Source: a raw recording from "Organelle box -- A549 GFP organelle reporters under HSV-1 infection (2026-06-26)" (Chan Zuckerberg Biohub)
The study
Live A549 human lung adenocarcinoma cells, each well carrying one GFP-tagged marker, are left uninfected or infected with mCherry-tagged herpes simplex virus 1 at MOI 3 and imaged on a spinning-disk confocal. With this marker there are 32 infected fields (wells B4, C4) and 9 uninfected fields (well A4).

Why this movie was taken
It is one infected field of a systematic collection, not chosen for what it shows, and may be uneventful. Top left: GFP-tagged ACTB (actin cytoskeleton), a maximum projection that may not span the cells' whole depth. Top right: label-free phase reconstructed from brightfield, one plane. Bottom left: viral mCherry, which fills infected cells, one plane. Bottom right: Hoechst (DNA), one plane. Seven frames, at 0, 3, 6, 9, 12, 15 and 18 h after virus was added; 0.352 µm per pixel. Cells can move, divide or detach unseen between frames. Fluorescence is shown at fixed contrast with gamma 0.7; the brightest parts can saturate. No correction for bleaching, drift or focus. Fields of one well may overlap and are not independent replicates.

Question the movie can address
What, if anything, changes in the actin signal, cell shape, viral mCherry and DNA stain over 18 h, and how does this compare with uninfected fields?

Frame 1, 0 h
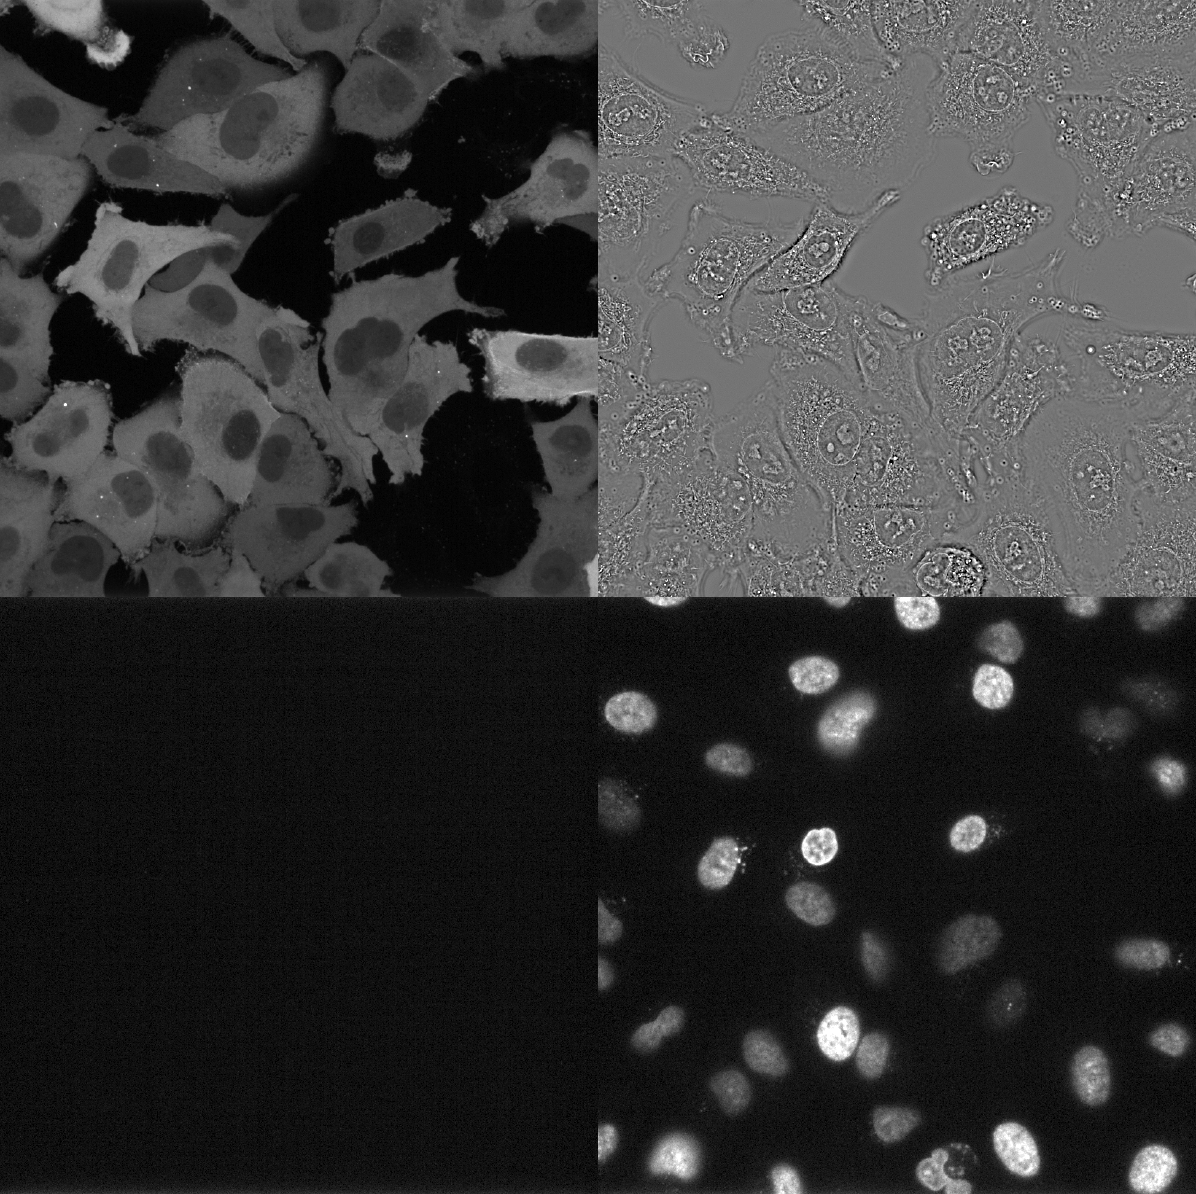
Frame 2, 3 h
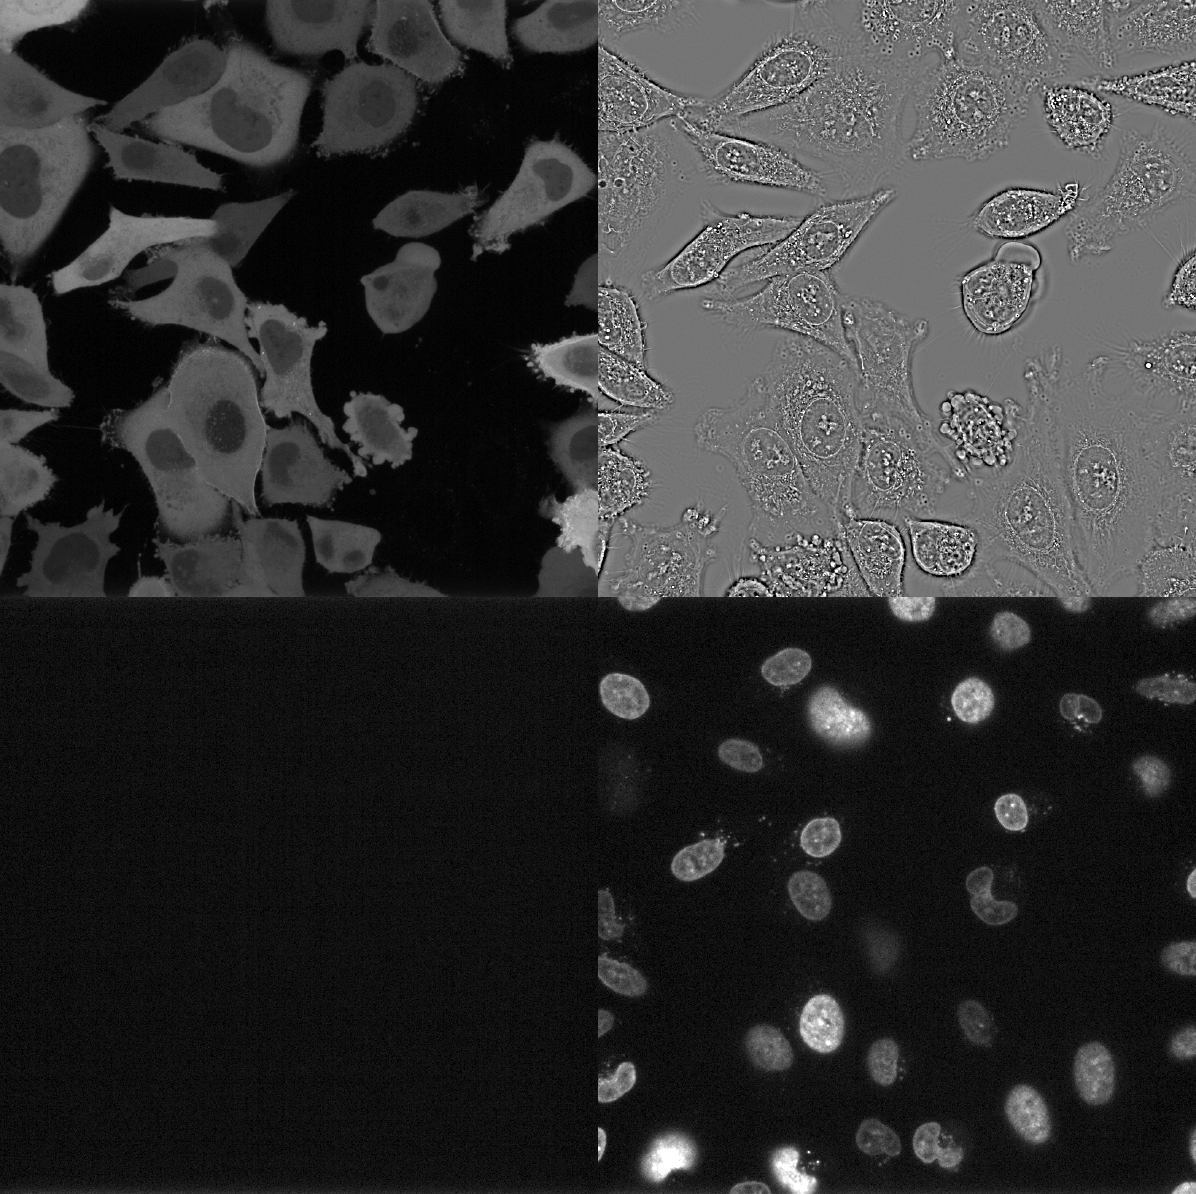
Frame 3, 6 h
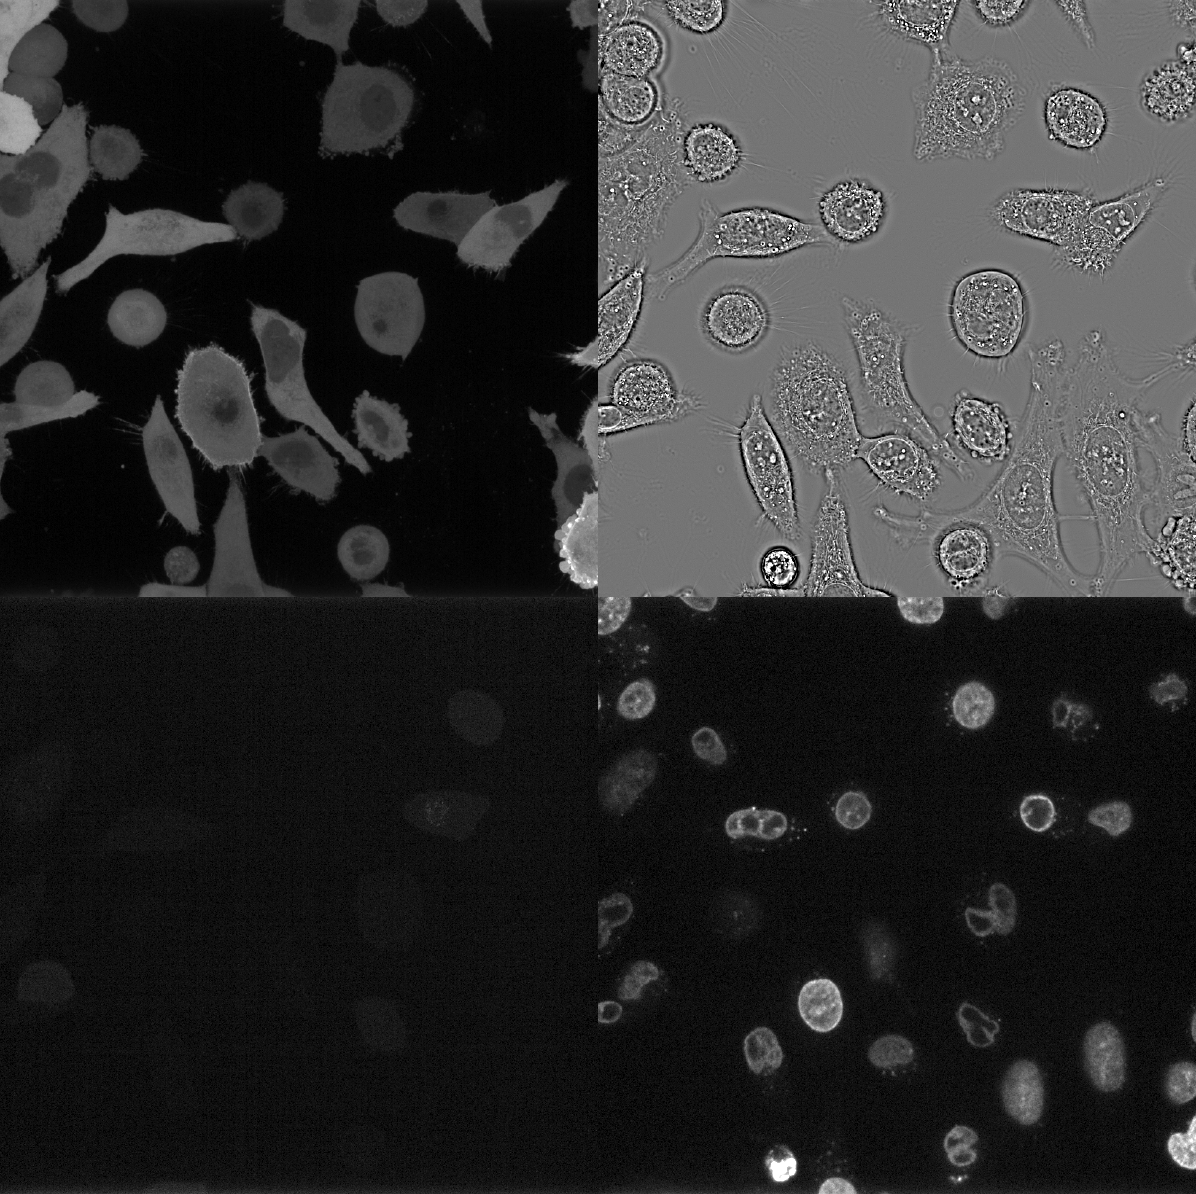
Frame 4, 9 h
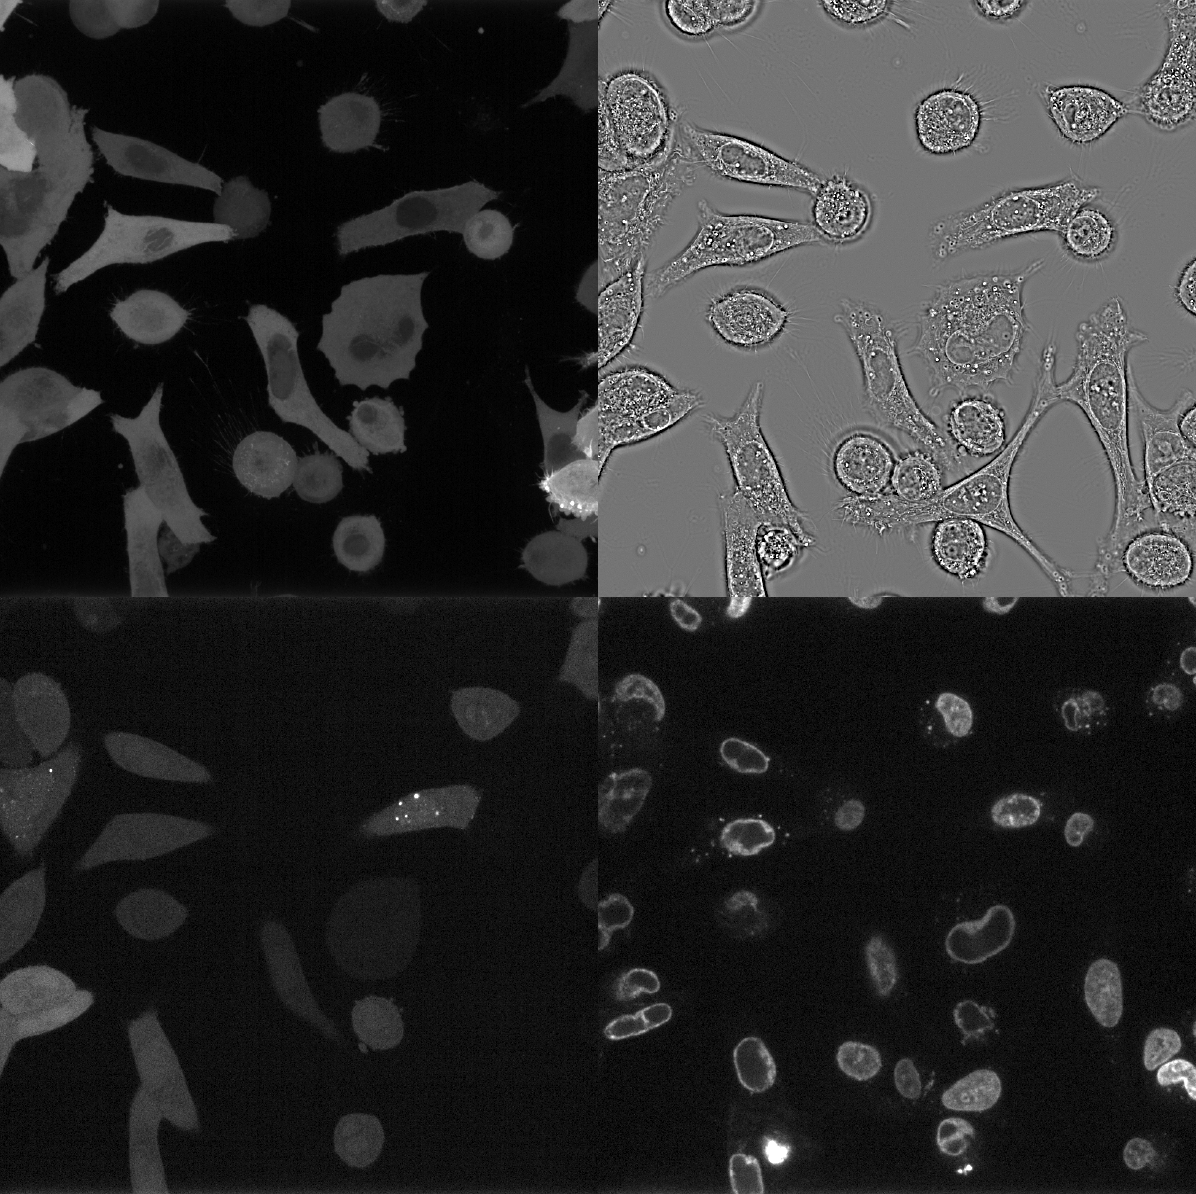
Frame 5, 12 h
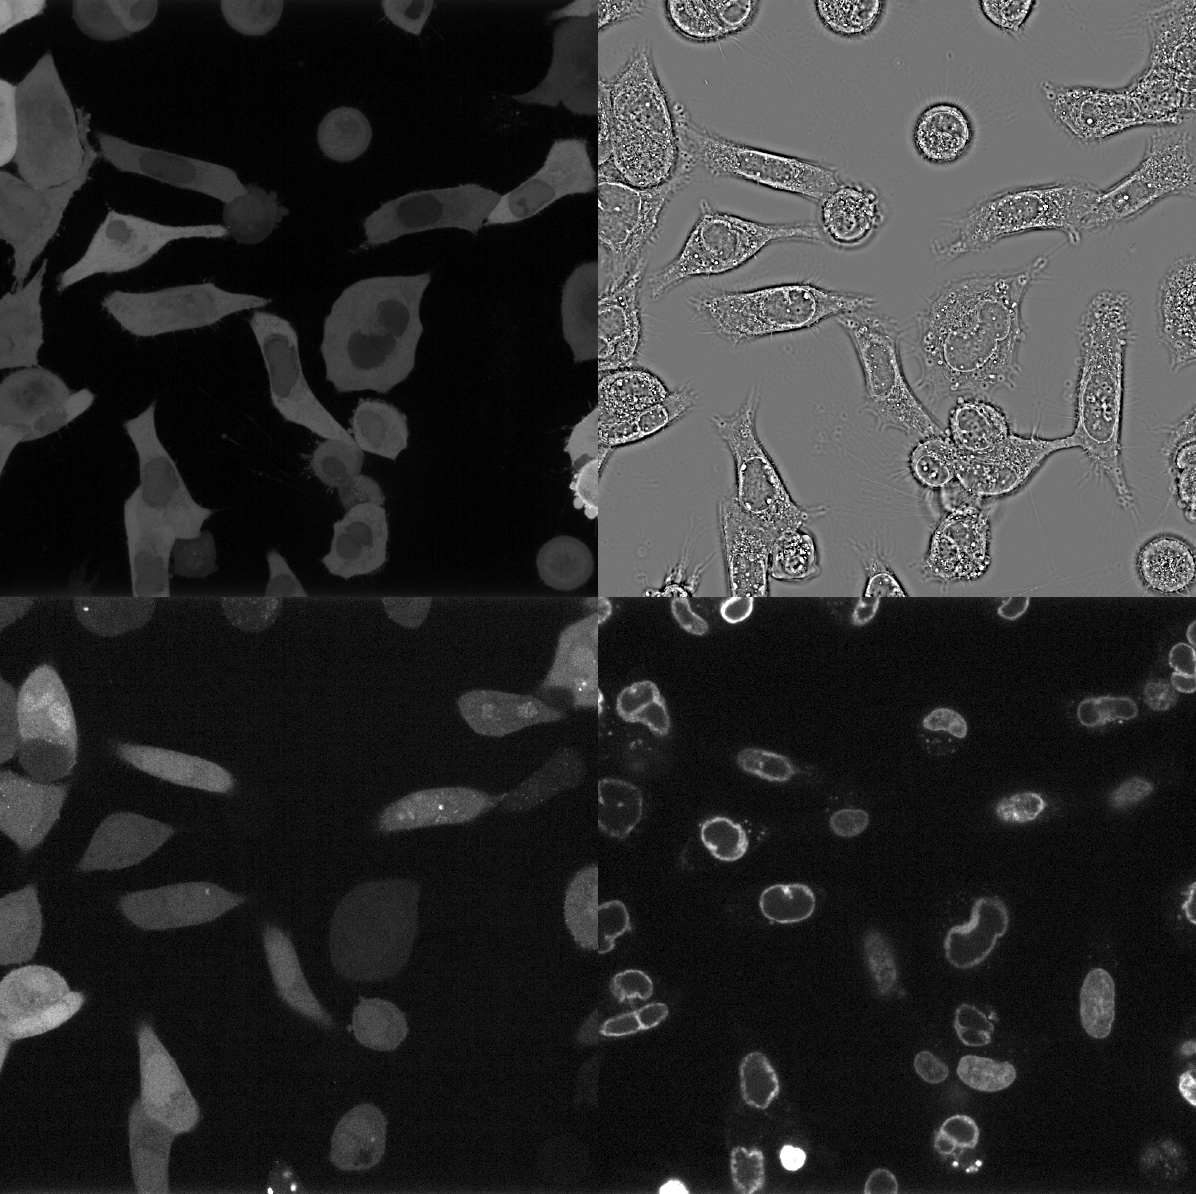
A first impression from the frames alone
Contraction before the reporter, then reversible rounding during infection. Seen: GFP-positive cover falls from about 68% to 52% by 3 h, before any mCherry, and to 31% by 6 h. Individual cells then change shape more than once. The bright cell beside the puncta cell is a spindle at 6 h, round at 9 h and elongated at 12 h. The lens-shaped cell is a spindle at 12 h with a cleared nucleus and round again at 15 h. Uninfected fields spread over the same hours. Known: HSV-1 infection rounds cells, usually described as a late, progressive effect. Inference: an entry-stage or immediate-early contraction may be followed by a tension-adhesion balance that can tip both ways, so adhesion machinery is not simply destroyed. Something else in the inoculum remains possible because the control may not have been mock-treated.

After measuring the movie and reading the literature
Herpes-infected lung cells shrink early; some re-spread
Within 6 hours of adding herpes simplex virus, cultured lung cells in all four fields examined covered about half to two-thirds of their starting area, and 7 of 18 rounded cells examined later flattened or stretched again, while most others stayed compact or could not be judged.

The tests that would settle cause (mock or inactivated inoculum, minute-scale imaging) do not exist in this archive. What follows is seen association plus marked inference.

HSV-1 usually is described as rounding cells progressively, late. Here A549 cells pull in early. The reader's figures hold: cover falls from about 0.68 to 0.52 by 3 h and 0.32 by 6 h, at every threshold, with a smaller fall in label-free phase. Hoechst counts do not fall between 0 and 3 h, so that step is contraction rather than loss. mCherry is undetectable at 3 h and faint at 6 h, so 'before the reporter' applies only to the first step and depends on reporter lag. All four infected fields shrank, to 0.48-0.69 of starting cover by 6 h; one had not begun at 3 h. Two uninfected fields, from one well, grew.

Some rounded cells recover shape. Among 18 isolated round bodies found by rule at 6-9 h in three infected fields, I judged, unblinded, that 7 clearly re-spread or elongated, 7 stayed compact or changed partially, and 4 were unscorable, one of them apparently dividing. The lens cell goes round, spindle (axis ratio 3.3), round, with viral signal and an emptied ring nucleus. The bright cell goes spindle, round, elongated, keeping its unusual GFP level, but its mCherry was at background when it rounded. The double-nucleus cell contracts and blebs by 3 h, then doubles its footprint, 624 to 1216 um2, between 6 and 9 h. Recovery is a minority event: field cover regains only 0-14%.

The projection shows footprint, not height or volume, and 3 h sampling can hide cycles or swaps; neither would make matching GFP and phase outlines go from round to spread in a cell with a recognisable nucleus. Control rounding is rare and carries mitotic figures.

The interpretation is partly earned. Infection as driver is likely but untested; no mock inoculum is recorded. No tension or adhesion was measured. Retained attachment fits HSV-1 pUL7-pUL51 stabilising focal adhesions, and early-high, late-low F-actin in HSV-1 infection offers another route.

The nearest paper opened reports volume oscillation for vaccinia but not HSV; its HSV series in HeLa had no time point between 0 and 8 h. Vaccinia contraction and re-spreading has a RhoC-ROCK mechanism. What is left as new is the same kind of sequence in a minority of cells in HSV-1-infected A549 wells. Older paywalled work on early HSV rounding was not reachable.

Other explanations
1) Inoculum or handling (medium, serum, debris, temperature): 20-25% as main cause of early contraction, and more plausible for its first 3 h. The record says only 'uninfected'. Against: contraction deepens or holds to 9 h and lasts to 18 h.
2) Mitosis: real for some cells. Infected B4_4 208,240 rounds, shows condensed clumps at 6 h, becomes two bodies at 9 h that spread and later form one outline; excluded from the 7. Controls round with mitotic figures. Below 10% for each of the 7, which show interphase-like or ring nuclei.
3) Swapped identities between 3 h frames: 10-15% for lens and bright cells, about 5% for the double-nucleus cell. Position, GFP level and nucleus argue against.
4) Ordinary uninfected-type shape cycling: cannot be excluded for bright cell and C4_9 388,316, which rounded before their own mCherry was visible, though control fields have few round cells.
5) Projection, threshold, fading: below 5% for the fall. A maximum projection records footprint, not volume or height, and GFP-negative cells are missed; 0 h haze may inflate starting cover, as the smaller phase fall suggests. It cannot turn a spindle round and back. Excerpting to 3 h could hide extra cycles or swaps.
6) Overlap or fusion enlarging outlines: applies to B4_10 pair, C4_9 313,536 and late outlines, not to the 6-9 h spread of the double-nucleus cell.

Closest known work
Nearest: PMC6249643 (opened, passages). Holo-tomography: vaccinia gives cycles of shrinkage and recovery; it states HSV does not oscillate in volume, which speaks against our novel reading. HSV-1-GFP in HeLa, MOI 10, showed CPE from 8-10 h, sampled at 0, 8, 10, 12, 14, 16 h. Differs: volume not footprint; HeLa not A549; 0-8 h uncovered.
PMC5425256 (opened, passages): vaccinia contracts HeLa cells, maximal about 3 h 40 min, then they re-spread; F11, RhoC-ROCK. Same sequence, other virus.
PMC5215335 (opened, passages): HSV-1 pUL7-pUL51 stabilises focal adhesions; mutants round faster. No reversible rounding in passages read.
PMC13431605 (opened, passages): HSV-1 F-actin in a biphasic course, +47% at 6 h, -46% at 12 h; US3 linked. Not tracked shape.
PMC5381265 (opened, passages): feline herpesvirus; early impedance spike partly from handling, no dramatic early actin rearrangement seen.
PMC2882321 and PMC5676043, opened, passages: ICP0 and microtubules; single-cell HSV-1 imaging. No re-spreading in passages read.
Left as new: contraction by 3-6 h and re-spreading of 7 of 18 rounded A549 bodies in HSV-1-infected wells.

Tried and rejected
Measurements against the reading: B4_10 cover did not fall by 3 h (0.99); phase cover fell less than GFP cover; net cover recovered only 5, 0, 12 and 14% from its minimum; 7 of 18 bodies did not clearly recover and 4 could not be scored; an infected cell appeared to divide.
Automatic linking flagged 6 transitions, 2 merging onto one B4_10 object, only one a strong round-type area gain in main; it missed lens and bright cells, so it is neither a rate nor a null. Low thresholds merged the lens cell with neighbours at 12 h (2648 um2); 35-50 fixed it. Integrated GFP was dropped as an identity check because it scales with footprint. B4_10 stacked pair and C4_9 313,536 (draped on a neighbour) rejected as clean cases. C4_0 360,545 enlarged only briefly at 12 h: counted as partial. The clean C4_9 cell at 275,200 (round at 3 h, spread by 9 h) falls outside the 6-9 h counting rule and is not in the 7. Final-hours areas of the double-nucleus cell were merged or masked by neighbours and are not used.

